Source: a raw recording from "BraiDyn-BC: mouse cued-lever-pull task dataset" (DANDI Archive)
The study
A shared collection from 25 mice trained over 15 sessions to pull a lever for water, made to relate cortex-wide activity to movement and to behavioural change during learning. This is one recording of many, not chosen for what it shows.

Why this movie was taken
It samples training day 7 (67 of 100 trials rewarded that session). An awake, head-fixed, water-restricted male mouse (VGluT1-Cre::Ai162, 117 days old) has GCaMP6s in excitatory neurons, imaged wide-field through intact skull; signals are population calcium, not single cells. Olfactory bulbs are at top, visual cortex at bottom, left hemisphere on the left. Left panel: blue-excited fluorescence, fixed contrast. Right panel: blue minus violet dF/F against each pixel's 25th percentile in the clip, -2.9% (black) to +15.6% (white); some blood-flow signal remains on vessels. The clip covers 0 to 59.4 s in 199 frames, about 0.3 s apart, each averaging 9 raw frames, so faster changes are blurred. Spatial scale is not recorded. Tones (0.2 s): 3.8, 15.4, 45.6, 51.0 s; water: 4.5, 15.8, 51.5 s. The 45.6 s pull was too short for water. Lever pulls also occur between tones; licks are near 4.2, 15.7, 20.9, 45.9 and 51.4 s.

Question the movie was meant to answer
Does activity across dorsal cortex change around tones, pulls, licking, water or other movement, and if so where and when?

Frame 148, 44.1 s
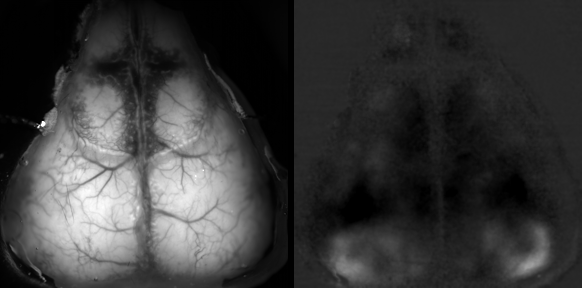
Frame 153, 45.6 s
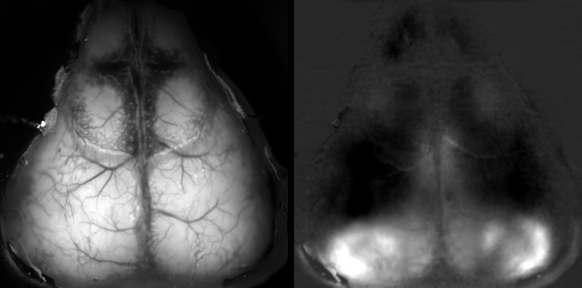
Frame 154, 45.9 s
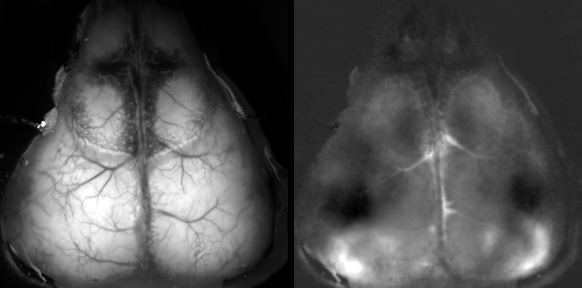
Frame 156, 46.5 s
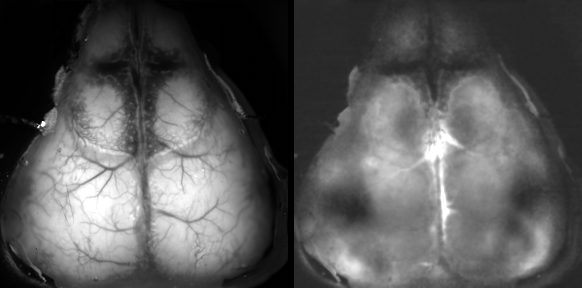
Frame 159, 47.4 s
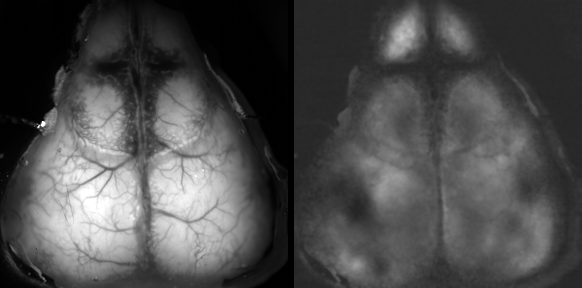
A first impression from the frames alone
Repeated visual and medial posterior pulses about 1.2 s apart in a still mouse, with lateral somatosensory cortex driven below baseline. Visual cortex peaks near 43.2, 44.4 and 45.6 s, and only the last peak coincides with a tone. At 45.6 s activity extends forward as a wedge on both sides of the midline while lateral somatosensory cortex sinks to the dark end of the scale. At 29.1 s a weaker version appears without tone or pull. From other work, posterior midline and lateral cortical networks can oppose each other in quiet animals. A pulsed series this strong just before a cue is less expected. It could be internal state, eye movements, visual input, or a rhythm faster than the 0.3 s sampling. Part of the lateral trough may be residual blood signal.

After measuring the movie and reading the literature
Some visual-cortex bursts coincide with tiny jerks
In a mouse that looks still, two sharp bursts in visual and nearby midline cortex fall on tiny jerks of the image, as do fewer than half of similar bursts in other recordings, while touch cortex was already quiet before the bursts began.

What could not be tested comes first: no face, eye or whisker video, no violet trace and no full-rate frames were available, so the cause of these bursts is open.

The first reader saw something real but joined things that separate on measurement. Visual cortex brightens at 43.2, 44.4 and 45.6 s by up to about 10%, in raw blue as well as after correction, with no flash or splice. Only 2 of 3 events are alike. The first is left-biased, builds over about a second and pairs with frontal cortex. The others appear within one 0.3 s frame in both hemispheres, with a midline wedge that is probably retrosplenial; at 45.6 s that wedge is partly contaminated by the sinus. Two intervals are not a rhythm, and 0 of 5 other movies show a regular train. The 29 s event is slow.

Somatosensory cortex is at its lowest here, but it sank before the first burst and its changes do not track the bursts (r -0.01). Small dips at the first two pulses speak for weak opposition; event averages in three other movies show slight rises. 'Driven below baseline' is unsupported.

The bursts are not peculiar to this clip: 4 of 6 movies and 3 of 4 mice have them, up to 20%.

Stillness is questionable. Vessel and skull edges far from visual cortex jerk by 0.06 and 0.08 pixel at the two sharp pulses. Frames 149-150 are the largest of 112 pull-free frames; the pulse at 45.6 s is 0.3 s before a pull. Across five movies 14 of 30 events (10 of 24 pull-free) have a jerk in the top tenth of frames. Enrichment is significant in main and two other mice, though those tests are biased by a few events near pulls, and null in the same mouse on days 9 and 12. Over all quiet frames jerk size hardly predicts visual change, and only 13 of the 60 largest quiet jerks carry a sharp visual rise. So a jerk is neither necessary nor sufficient; a subset of bursts is probably twitch- or eye-movement-linked, the rest may be internal.

The passages read in the source paper plot visual, retrosplenial and bulb traces around pulls but do not describe these bursts. The nearest opened paper, PMC12894671, reports spontaneous V1 oscillations with retrosplenial partners; PMC13326863 reports whole-body twitches with whisking. What is left as new is partial coincidence of the two, in few movies. The dataset's 100 Hz face and eye video aligned to 30 Hz calcium would decide it.

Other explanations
Purely internal visual-retrosplenial bursts in quiet wakefulness (30%). For: 16 of 30 events lack a top-decile jerk; low load and dim bulb at 43 s; collapse and undershoot after frame 149. Against: sharpest pulses fall on the largest quiet jerks in several movies. 5 Hz cannot be tested at 0.3 s.
Visual input, blink or eye movement as sole cause (13%). For: ring and patch shapes in V1, V1 with medial cortex. Against: no background flash; eye video unavailable.
Tone or pull preparation for the third pulse only: possible, since frame 153 is the tone bin and a pull follows 0.3 s later. Against: no comparable fast V1 jump at the 15.4 s tone; frame 149 has no tone.
Motion or blood artefact (5%). Against: a shift under 0.1 px should alter edges, not give a smooth 10% V1 rise; raw blue shows it. The midline sinus rises at 153, so that wedge is partly contaminated, less so at 149.
Epileptiform GCaMP events (2%): usually anterolateral (PMC5604087); source reports none.
Visual/medial network pushing somatosensory cortex down: not supported. The trough starts earlier; event averages show no fall in main and small rises in other2, other4, other5. Small dips at 145 and 149 and somatosensory cortex staying dark in images of other movies leave a weak spatial opposition open.

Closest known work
Nearest: PMC12894671 (opened): awake-mouse wide-field voltage imaging; spontaneous and evoked 5 Hz bouts in V1 with retrosplenial co-oscillation, shown mainly for evoked bouts. Same: V1-retrosplenial pairing without a stimulus. Left as new: partial coincidence with image jerks, isolated calcium bursts.
PMC13326863 (opened): brief whisking events accompany subtle whole-body twitches and pupil dilation, represented in auditory cortex; tones can trigger them. Differs: auditory cortex, two-photon, no visual-medial map.
PMC6510533 (opened): bilateral ongoing fluctuations, strongest near the midline and medial visual areas. Differs: no isolated bursts or twitch alignment in passages read.
PMC4458613 (opened): visual stimuli activate retrosplenial and medial M2/cingulate cortex. Differs: evoked.
PMC5604087 (opened): epileptiform events in GCaMP6 lines, mostly anterolateral.
PMC10506534, PMC9534749 (not opened, abstracts): saccade-related V1 activity. Spontaneous motif paper Mohajerani 2013 (cited in PMC4458613) not opened.

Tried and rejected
Flash, duplicates, saturation: rejected. Blood-flow subtraction as sole cause: rejected, raw blue agrees. Coarse phase correlation saw no motion at pulses; a vessel-edge fit did, repeated on the anterior image.
Could processing have produced it? Averaging 9 frames blurs onset and order and could alias a faster rhythm into a 1.2 s train. The 25th-percentile baseline sets what counts as 'below baseline'. The one-minute excerpt gives only three pulses. Author motion correction and 8-bit video could distort sub-pixel shifts. None would make a smooth 10% V1 rise in raw blue.
Per-pulse somatosensory suppression: no average effect, small dips noted. Fixed 1.2 s interval: not seen elsewhere. Detector in a check crashed at the last movie with no events found, so no pooled histogram. V1 events were chosen before jerks were measured; the 90th-percentile count was made afterwards from a check. Bulb-V1 opposition: correlation near zero or positive.

